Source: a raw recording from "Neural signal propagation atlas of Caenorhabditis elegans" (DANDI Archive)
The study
The authors stimulate single head neurons one at a time, usually about every 30 s, with a cell-sized two-photon spot while imaging calcium across the head of immobilized, awake C. elegans, and compare how activity propagates with the anatomical wiring.

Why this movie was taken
It is one of 113 wild-type-background recordings collected for the atlas; this excerpt was not chosen for what it shows and may be uneventful. L4 larva, strain AML462, expressing nuclear GCaMP6s (brighter = more calcium) and the light-activated actuator GUR-3/PRDX-2 throughout its neurons. Left: fluorescence; small spots are neuronal nuclei, much larger blobs probably not neurons. Right: dF/F against the first 7 s, orange up, blue down, saturating at +/-60%, each frame averaged with the one before; movement gives paired orange and blue edges. Spinning-disk maximum projections of about 25 planes, 2 volumes/s, 119 frames, 0 to 58.99 s; no motion or bleaching correction, scale not recorded. A ring marks the laser's aim from 3 s before each pulse, red during it: FLP (side not given), 7.3-7.8 s, 72% from left, 42% from top of each panel; an unidentified neuron, 38.1-38.6 s, 77%, 22%. A flash only during a pulse can be laser artefact.

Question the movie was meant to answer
Does calcium change in the targeted neuron or in other neurons after each pulse, and if so where, when and in which direction?

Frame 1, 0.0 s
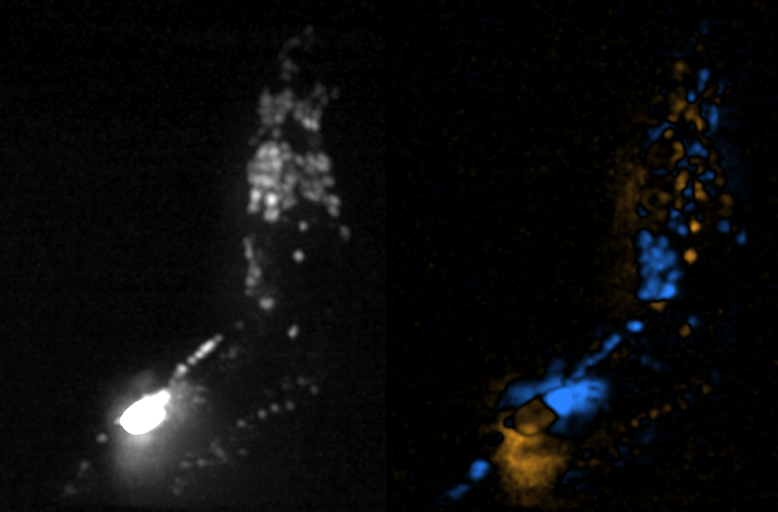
The worm's head nervous system is at rest here, before any stimulus. Neuronal nuclei pack into ganglia, sparse toward what is probably the nose and dense farther back; the darker cleft between their lobes is probably the pharynx and surrounding neuropil. Smaller groups and strings of nuclei trail backward, some perhaps belonging to the ventral cord. The huge saturated body is too large for a neuron and could be a coelomocyte or gut tissue.

Worm neurons mostly signal with graded potentials through synapses, gap junctions and neuropeptides. Depolarization admits calcium, which nuclear GCaMP6s reports slowly. The two-photon pulse should activate GUR-3/PRDX-2 and depolarize one cell. The first target, FLP, is known from other work as a nociceptive head mechanosensor that probably drives the backward-command interneurons through synapses (PMC3145979), so its activation might spread to them.

Brightness differs between nuclei, but expression could cause that as much as calcium. A compact group behind the main ganglia sits far below its baseline average and the large body shows paired gain and loss. This first volume has no earlier one to be averaged with, so such differences across whole groups may only reflect which depths one sweep covered. Neither can be called a calcium response or movement.

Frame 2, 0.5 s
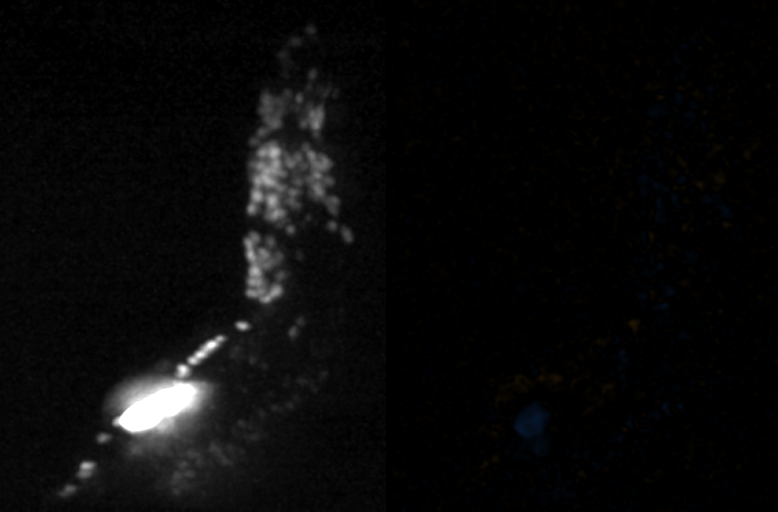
The head neurons are still at rest, and the apparent change is better explained by which depths were sampled than by calcium. The whole compact group behind the main ganglia goes from sparse to full in one 0.5 s step, while several isolated nuclei beside and behind it fade or vanish. Nuclear GCaMP6s would not normally let so many cells rise together that fast. The two volumes probably covered different planes, and once they are averaged the group sits at baseline, so its earlier deficit was not lower activity. A quick body shift is possible but not needed.

With the group in view, its nuclei lead into a single-file string that resumes beyond the large body. That arrangement suggests the retrovesicular ganglion feeding into the ventral nerve cord, which would put the ventral side there. The remaining deviations are faint and scattered, giving a quiet reference before FLP is stimulated.

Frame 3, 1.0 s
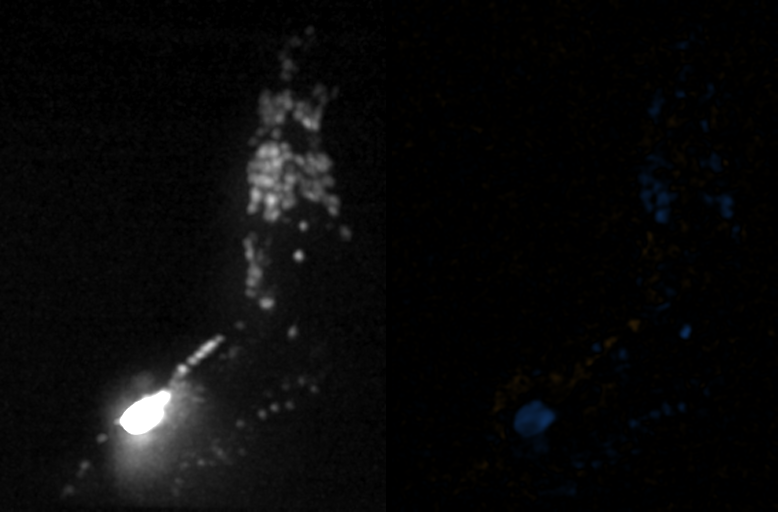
The head neurons remain unstimulated, and nothing here needs a calcium explanation. Much of the putative retrovesicular group drops out in one volume, while isolated nuclei across from it and a faint row farther back return, and the large body changes outline. Real calcium signals would not switch whole sets of cells off and back on every half second, because nuclear GCaMP6s decays more slowly than that. The optical volume is probably sampling slightly different depths on successive sweeps, with the first and third volumes sharing one phase.

The two-volume averaging largely cancels this flicker, so the weak deficit left in nuclei along the rear of the main ganglia on both sides, in one isolated nucleus behind them and in the large body is more informative. These cells may be slightly less active than they will be later in the baseline, but a small positional drift could produce the same pattern.

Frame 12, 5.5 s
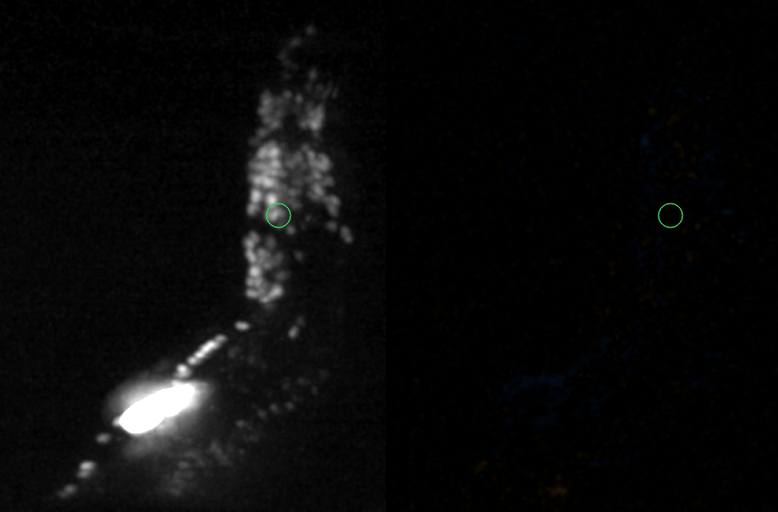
The head neurons stay at rest through this interval, with no sustained calcium change in any cell before FLP is stimulated. The putative retrovesicular group looks full again, but it is sparse at every whole second and full at each half second shown. This supports alternating depth sampling, probably from successive sweeps in opposite directions, rather than activity in those motor neurons and interneurons.

The deficit along the rear of the main ganglia is gone, so those cells have no lasting difference from baseline. Nuclei in the ganglia and nerve cord brighten faintly together around 2.0-2.5 s. From 3.0 to 4.5 s the large body and the faint row across from the cord rise together, the body by about 15% at 4.0 s, while the cord string dips slightly and thin paired edges cross the ganglia. All of this fades by 5.0-5.5 s, as a slight tilt or shift of tissue would.

The aim now rests on a nucleus at the rear margin of the main ganglia, plausible for FLP in the lateral ganglion. It is near baseline, though other nuclei may overlap it in depth.

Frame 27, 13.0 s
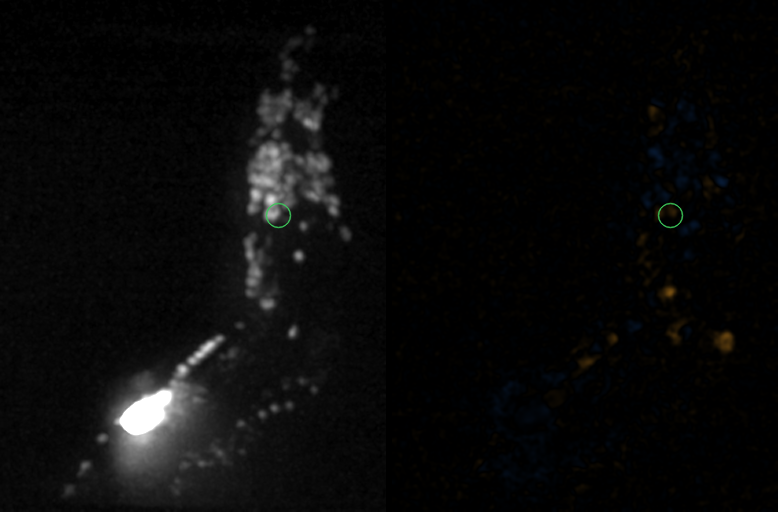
FLP probably responded to its pulse with a modest calcium rise. A weak lift of empty background at 7.5 s marks stray laser light, and averaging carries it into 8.0 s. Beyond that the nucleus stays about 10% above its start, is highest at roughly 20-30% from 10.0 to 11.5 s and is weaker by 13.0 s. Few other ganglion nuclei gain as much. Slow influx and nuclear GCaMP6s kinetics would fit, but the retrovesicular group and cord string brighten together at 10.0-10.5 s, so a tissue shift may add to the peak, and an overlapping cell could contribute.

One spot near the back of the putative retrovesicular group brightens from about 8-9 s and stays up, making it one candidate for spread from FLP. One nucleus at the ventral edge of the anterior ganglion steps up by about a third at 10.0 s in both depth phases and holds to 11.5 s, about 3 s after the pulse. It is a second candidate, though a smaller lift at 6.0-6.5 s preceded the pulse.

Two dim patches farther back rise at 9.5-10.5 s and persist. The larger is broad for a single nucleus, so it may not be neuronal. Many nuclei in the main ganglia fall slightly below baseline, but this is already starting at 7.0 s, so drift or bleaching is as likely as inhibition.

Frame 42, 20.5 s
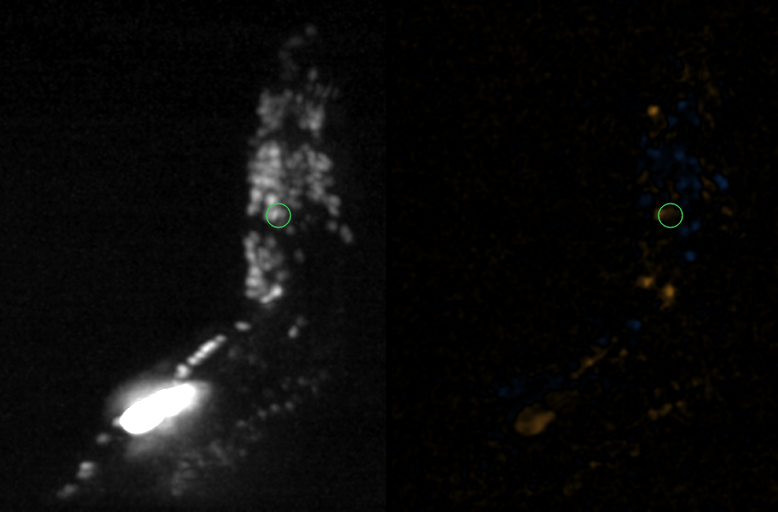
The clearest calcium change is now a sustained rise in single cells rather than a wave through the head. The spot at the back of the putative retrovesicular group stays above baseline through 20.5 s, about 13 s after the FLP pulse. The nucleus at the ventral edge of the anterior ganglion, up since about 10 s, dips at 15.0-15.5 s and then climbs higher, to roughly 40-50% above its start from 17 s onward. Its onset about 3 s after the pulse would suit spread from FLP, but its stepwise growth leaves spontaneous activity equally open. A second retrovesicular spot appears only at about 20 s and needs confirming.

FLP's own nucleus stays only weakly above baseline, so its modest response has neither grown nor clearly ended. The two patches behind the retrovesicular group fade by about 17 s; they may be non-neuronal calcium or moving tissue. The large body and the row across from the cord rise as the cord string dips around 15.0-15.5 s, and body and row rise again at 20.5 s, much as before the pulse at 4.0 s. That suits movement, as does the cord string's rise as a unit at 19 s. Many ganglion nuclei remain slightly low, without a new step to mark inhibition.

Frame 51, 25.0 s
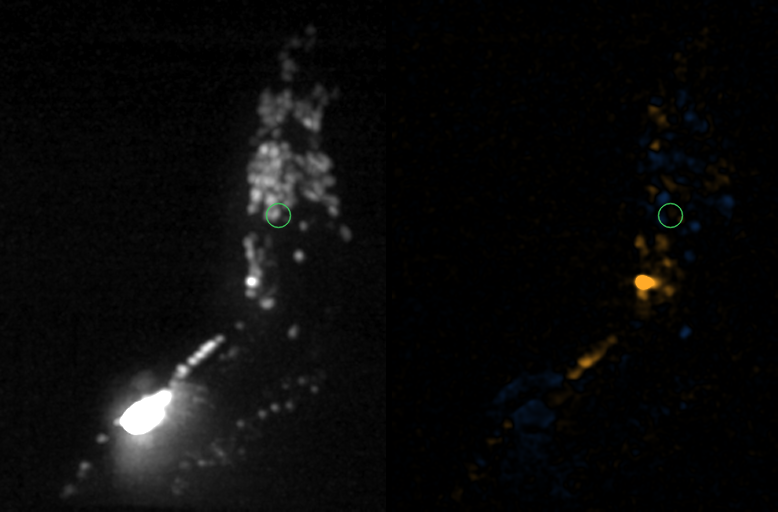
A single neuron in the putative retrovesicular group now undergoes the strongest calcium rise so far. This is the second spot flagged at 20.5 s: it is modest through 21 s, climbs steeply by 22 s and keeps climbing more slowly to about 25 s, at least doubling in brightness. Its apparent plateau is partly saturation of the display. It stays in place and is bright in both depth phases, so sampling cannot explain it, and no laser was on. Beginning about 12-13 s after the FLP pulse, it is unlikely to be direct synaptic spread; spontaneous activity is simpler, though slow peptide signalling remains possible.

Fainter rises appear in neighbouring nuclei from about 23 s, which may be the bright neuron's glow. The cord string dips at 21-21.5 s while the large body and the row across from it are raised, then swings up from 22.5 to 25 s, so its gain is more like movement than a motor-circuit shift.

FLP is close to baseline by 24-25 s, so its modest response has probably ended. The anterior ganglion nucleus stays raised until about 23.5 s, then weakens amid paired edges suggesting a small shift. The first retrovesicular spot stays modestly raised.

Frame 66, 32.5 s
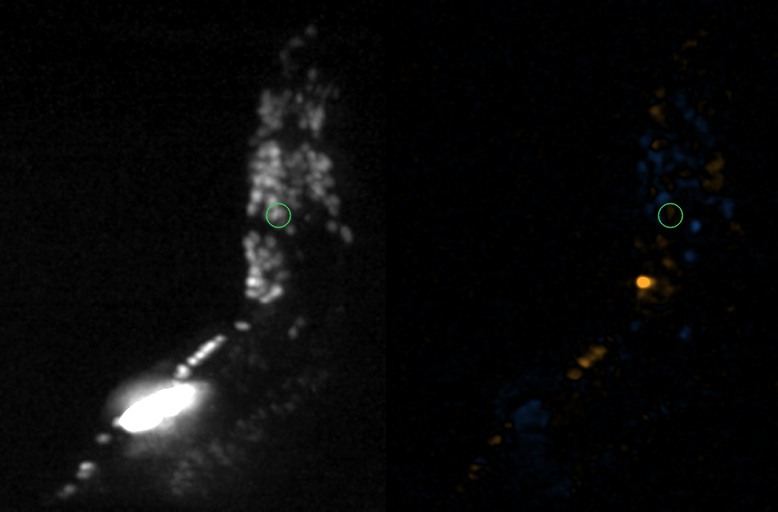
The strongly active neuron in the putative retrovesicular group is slowly coming down. Its calcium peaked around 25-26 s, with the exact top hidden by saturation, then its raised area shrinks and dims through 32.5 s, though it stays well above baseline. A rise over about 4-5 s followed by a decline over many seconds fits one bout of calcium entry, with slow clearance and slow nuclear GCaMP6s decay; weaker continuing drive could also keep it up. Its neighbours fade alongside it, so their earlier rise was probably partly its glow.

The nerve cord string loses most of its gain between 25 and 26 s, swings up strongly at 28-28.5 s and varies afterwards. Such fast change as a unit favours movement or sampling, weakening a shared motor-circuit explanation.

One new cell becomes active in the main ganglia, on the edge away from the retrovesicular group. After a small lift around 25-26 s, this nucleus reaches about two thirds above its start at 28.0-28.5 s in both depth phases, stays up through 31 s and is near baseline by 32.5 s. Neighbouring nuclei keep their places, so a calcium rise is likelier than displacement. Coming 20 s after the pulse, it is more simply spontaneous than FLP-driven. FLP itself remains near baseline.

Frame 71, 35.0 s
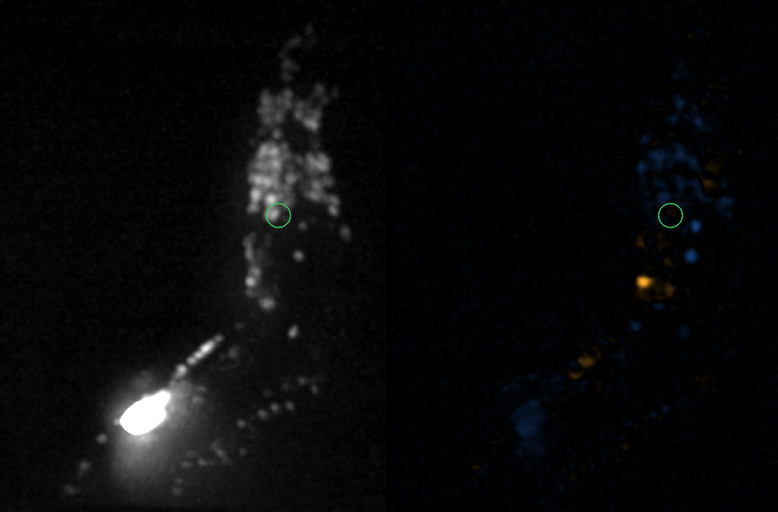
The head network is settling rather than responding to anything new, and FLP stays near baseline ahead of the second pulse. The strongly active neuron in the putative retrovesicular group keeps losing calcium slowly: its raised area is smaller by 35.0 s but still clearly above baseline, about 9-10 s after its peak. That long tail fits slow clearance and sensor decay, perhaps with some residual drive. The first retrovesicular spot is still modestly raised as well, long after FLP's pulse, which suggests continuing activity more than one decaying event.

The nucleus at the edge of the main ganglia, across from the retrovesicular group, has returned to baseline or slightly below, ending a calcium bout of about 5 s. The cord string keeps a smaller gain from 33 s on, while the large body is slightly low, still more like tissue position than activity.

Two isolated nuclei just behind the main ganglia on the side away from the retrovesicular group stay below baseline throughout. They tend to rise and fall together and are caught fully in only one depth phase, so depth drift is a simpler cause than inhibition. Many ganglion nuclei are also slightly low by 35.0 s. These deficits need to be allowed for when judging the next pulse.

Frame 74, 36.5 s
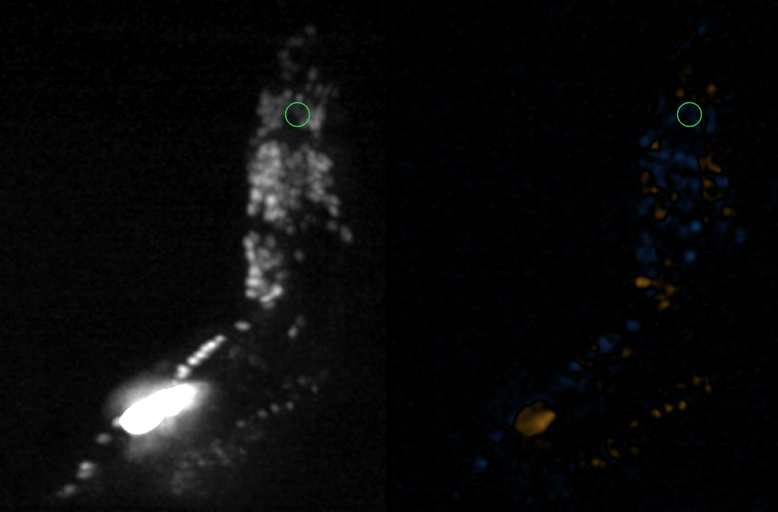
The worm's tissue probably shifted slightly in depth here, and no neuron shows a convincing new calcium rise before the second pulse. From 35.0 to 36.5 s the large body moves from below to above baseline and the faint row of nuclei across from the nerve cord brightens together, while the cord string and the nucleus leading into it fall below baseline by 36.0 s. Such opposite changes in whole sets of cells, alongside mixed gains and losses on the ganglion nuclei, suit a small tilt or contraction moving tissue through the sampled planes. The large body and row rose together in the same way before any pulse, at 4.0 s. A true calcium rise in the large body, if it is gut, cannot be excluded.

The strongly active neuron in the putative retrovesicular group keeps fading and is now only moderately raised, so its bout is nearing its end, though the shift may exaggerate the last step.

The aim now lies between the lobes of the anterior ganglion, where the target is dim and near or slightly below baseline. Its response should be judged against this shifted state.

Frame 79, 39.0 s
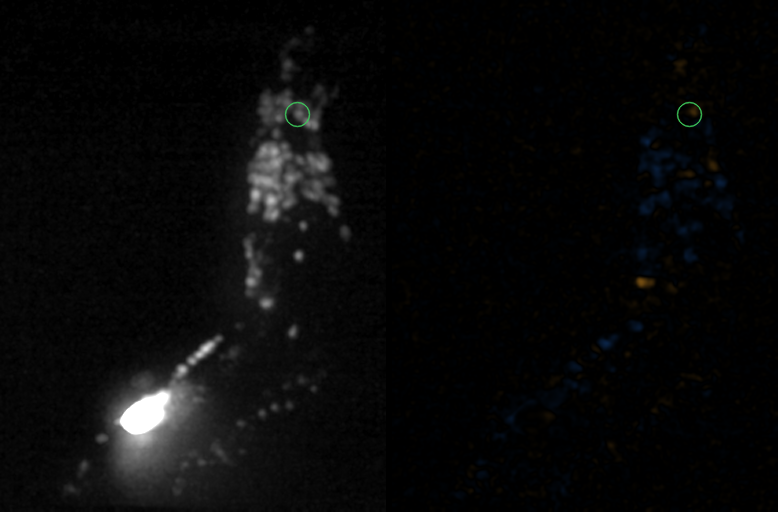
The second target neuron brightens with its pulse, but nothing yet shows that calcium entered it. The aimed nucleus, near baseline through 37.5 s, is raised in the volumes at 38.0 and 38.5 s, the two that overlap the pulse. Empty background lifts in those same two volumes, so stray laser light explains at least part of the gain. The background lift is gone at 39.0 s. The faint gain left in the nucleus could be early calcium entry, but averaging carries half of the previous volume into it, so persistence must decide.

No other neuron shows a convincing new response. The large body and the row across from the cord return to near baseline by 39.0 s, and the cord string swings up, then below baseline; this reversal strengthens the tissue-shift explanation. The active retrovesicular neuron remains moderately raised, its bout not quite over. The low ganglion nuclei were already low before the pulse, so they give no evidence of inhibition.

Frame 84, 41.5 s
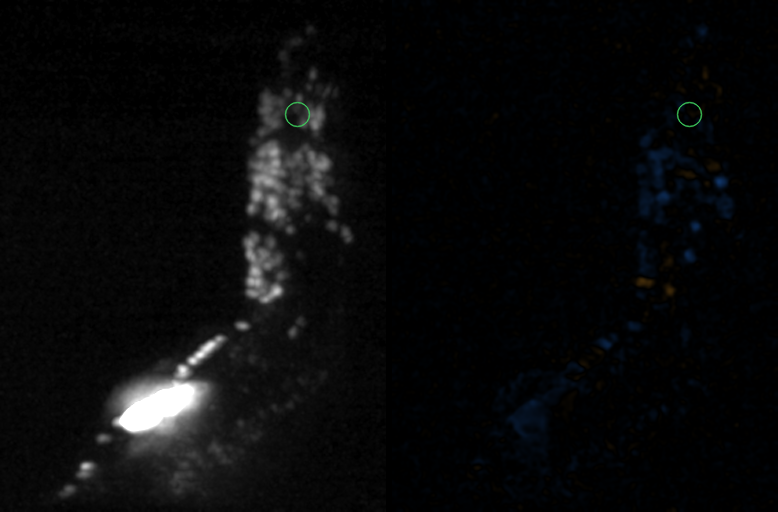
The second target neuron shows no sustained calcium rise, so its pulse has probably produced no detectable response. The nucleus has lost most of its faint gain by 39.5 s, is near or slightly below baseline at 40.0 s and has only a trace at 41.0 s. The early lift was therefore more likely stray laser light or tissue shift than calcium entry, although a weak, brief response cannot be excluded.

Around 40.0-40.5 s the retrovesicular group and cord string brighten together, then fall back by 41.5 s, while the large body shows opposing gains and losses. That again favours a small tissue movement over motor-circuit activation.

The previously active retrovesicular neuron stays modestly raised, so its slow decline continues beneath this disturbance. The nucleus at the edge of the main ganglia that had its own calcium bout near 28-31 s is now distinctly below baseline from 40.5 s, in both depth phases. Its fall steepens 2-3 s after the second pulse, which makes it the best candidate for a decrease, but it was already sinking from 32.5 to 37.5 s, so inhibition by the target is unproven.

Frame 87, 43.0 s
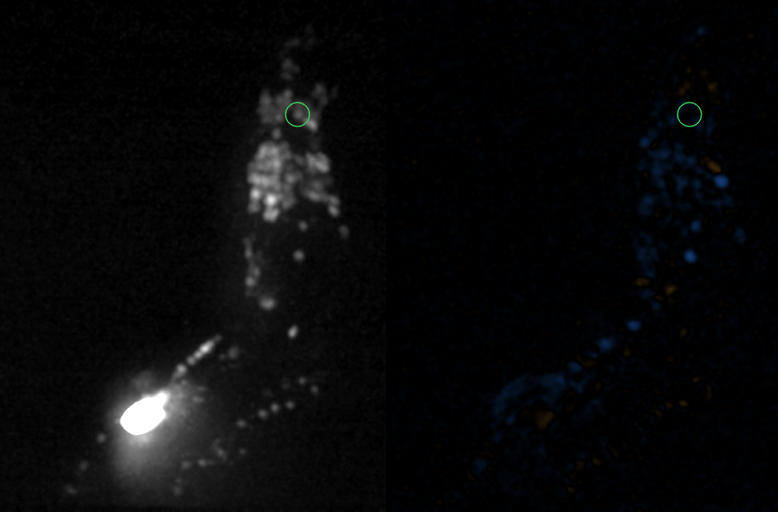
About 5 s after the second pulse, the target neuron still shows no calcium rise, so a delayed response of its own now looks unlikely too. Its nucleus stays near baseline from 41.5 to 43.0 s.

The tissue probably shifted again. By 43.0 s the cord string and the nucleus leading into it fall below baseline, the row across from them lifts slightly, and the large body shows mixed loss and gain. This repeats the opposing pattern of 36.0-36.5 s more weakly, so it need not mean that motor neurons fell silent.

The two retrovesicular spots keep only small rises, smaller at 43.0 s for the strongly active one, consistent with its bout approaching its end, though the shift may exaggerate the last step. The nucleus at the ganglion edge sinks further, to roughly half its starting brightness, in both depth phases. Weak dimming across the ganglia is only a few percent, so bleaching cannot account for it; falling calcium is more likely, with a small depth change possible. The isolated nuclei behind it also stay low, but they vary together and are more easily explained by depth drift.

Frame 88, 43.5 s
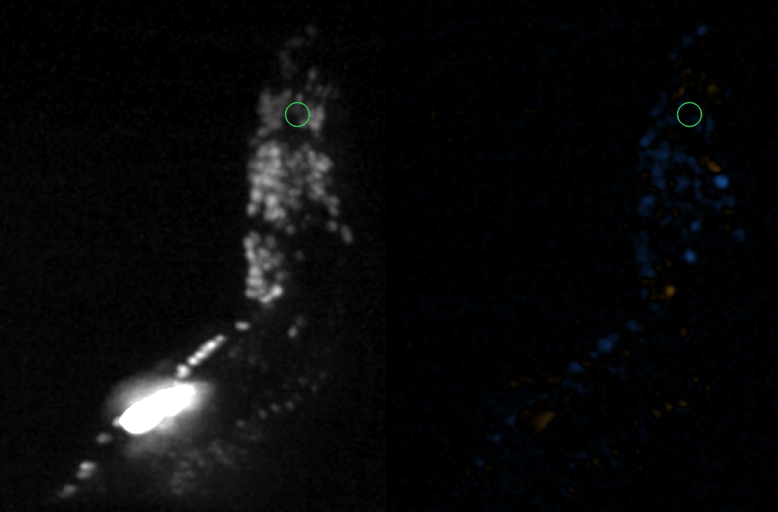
The head network is essentially unchanged, and about 5 s after the second pulse the target neuron still sits near baseline with no late calcium rise. The putative retrovesicular group looks full again only because this volume samples the other depth phase. Once averaging offsets that alternation, no new calcium rise appears in the group as a whole.

One neuron at the back of that group remains modestly raised and stands out slightly more than at 43.0 s, while the strongly active one beside it has nearly vanished. The raised neuron is the spot that first brightened soon after FLP's pulse. Having stayed up for some 35 s, it probably has continuing activity rather than only sensor decay, though the small rebound itself is within frame-to-frame flicker.

The nerve cord string stays below baseline, and the loss around the large body mostly clears, as expected if the tissue shift is partly reversing. The ganglion-edge nucleus is still sinking slightly and the isolated nuclei stay low; without a repeat of the pulse, inhibition remains unproven.

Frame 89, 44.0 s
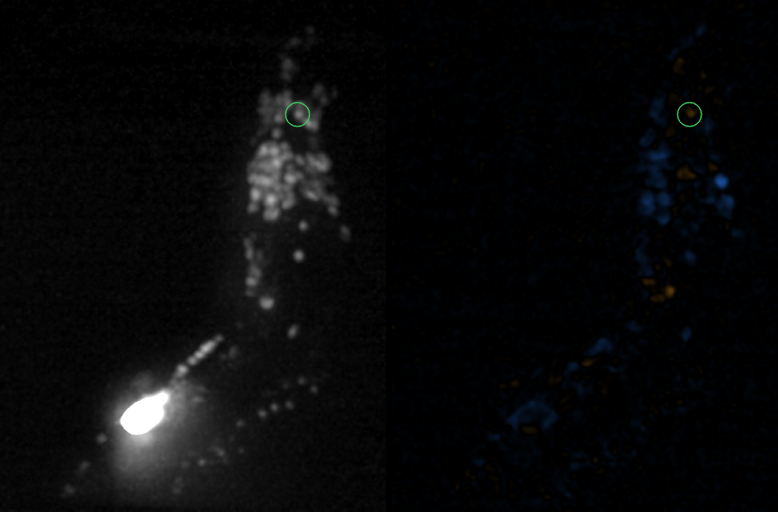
The head network still shows no new calcium rise, and most differences over this half second are tissue position. The target nucleus regains a faint trace above baseline about 6 s after its pulse, but it was flat a volume earlier and a weak trace came and went near 41 s. It would have to persist and grow before counting as a late response.

A small patch between the lobes of the main ganglia rises while ventral rear nuclei look lower. Such mixed changes within one volume suit a small shift in depth better than coordinated excitation and inhibition. The large body also turns from slightly above to slightly below baseline.

The neuron at the back of the putative retrovesicular group stays modestly raised, extending a long, weak elevation. The low ganglion-edge nucleus is near its lowest, at about half its starting brightness or less, and it is low in both depth phases while its neighbours hold their positions, so a real loss of calcium there is likelier than displacement. One isolated nucleus behind it is nearer baseline, so that deficit at least probably depends partly on sampling rather than steady inhibition.

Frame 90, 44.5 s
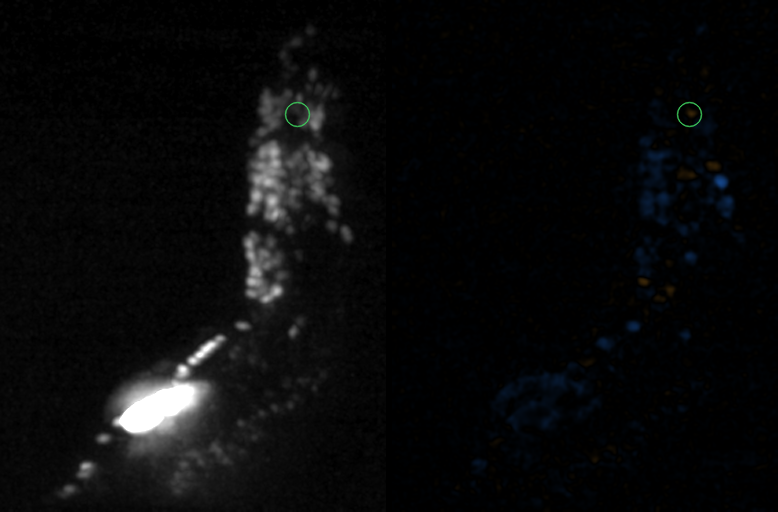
The head network still shows no new calcium rise. The second target's faint trace persists about 6 s after its pulse but does not grow, and because each frame is averaged with the one before, this is barely independent confirmation. A late response therefore remains unsupported.

The nucleus at the ganglion edge stays clearly low, and a small gain just anterior to it is now more distinct. A neighbouring gain and loss would arise if the nucleus had shifted, but the loss is much larger than the gain, it appears in both depth phases, and the surrounding nuclei have not moved. A fall in this cell's calcium is therefore the better reading, with some local displacement possible. Because the fall began before the second pulse, its cause is open.

The neuron at the back of the putative retrovesicular group keeps only a small rise, weaker than at 44.0 s. The nucleus leading into the nerve cord dips more distinctly and the large body is diffusely low; without a lasting trend, tissue position explains these better than silencing.

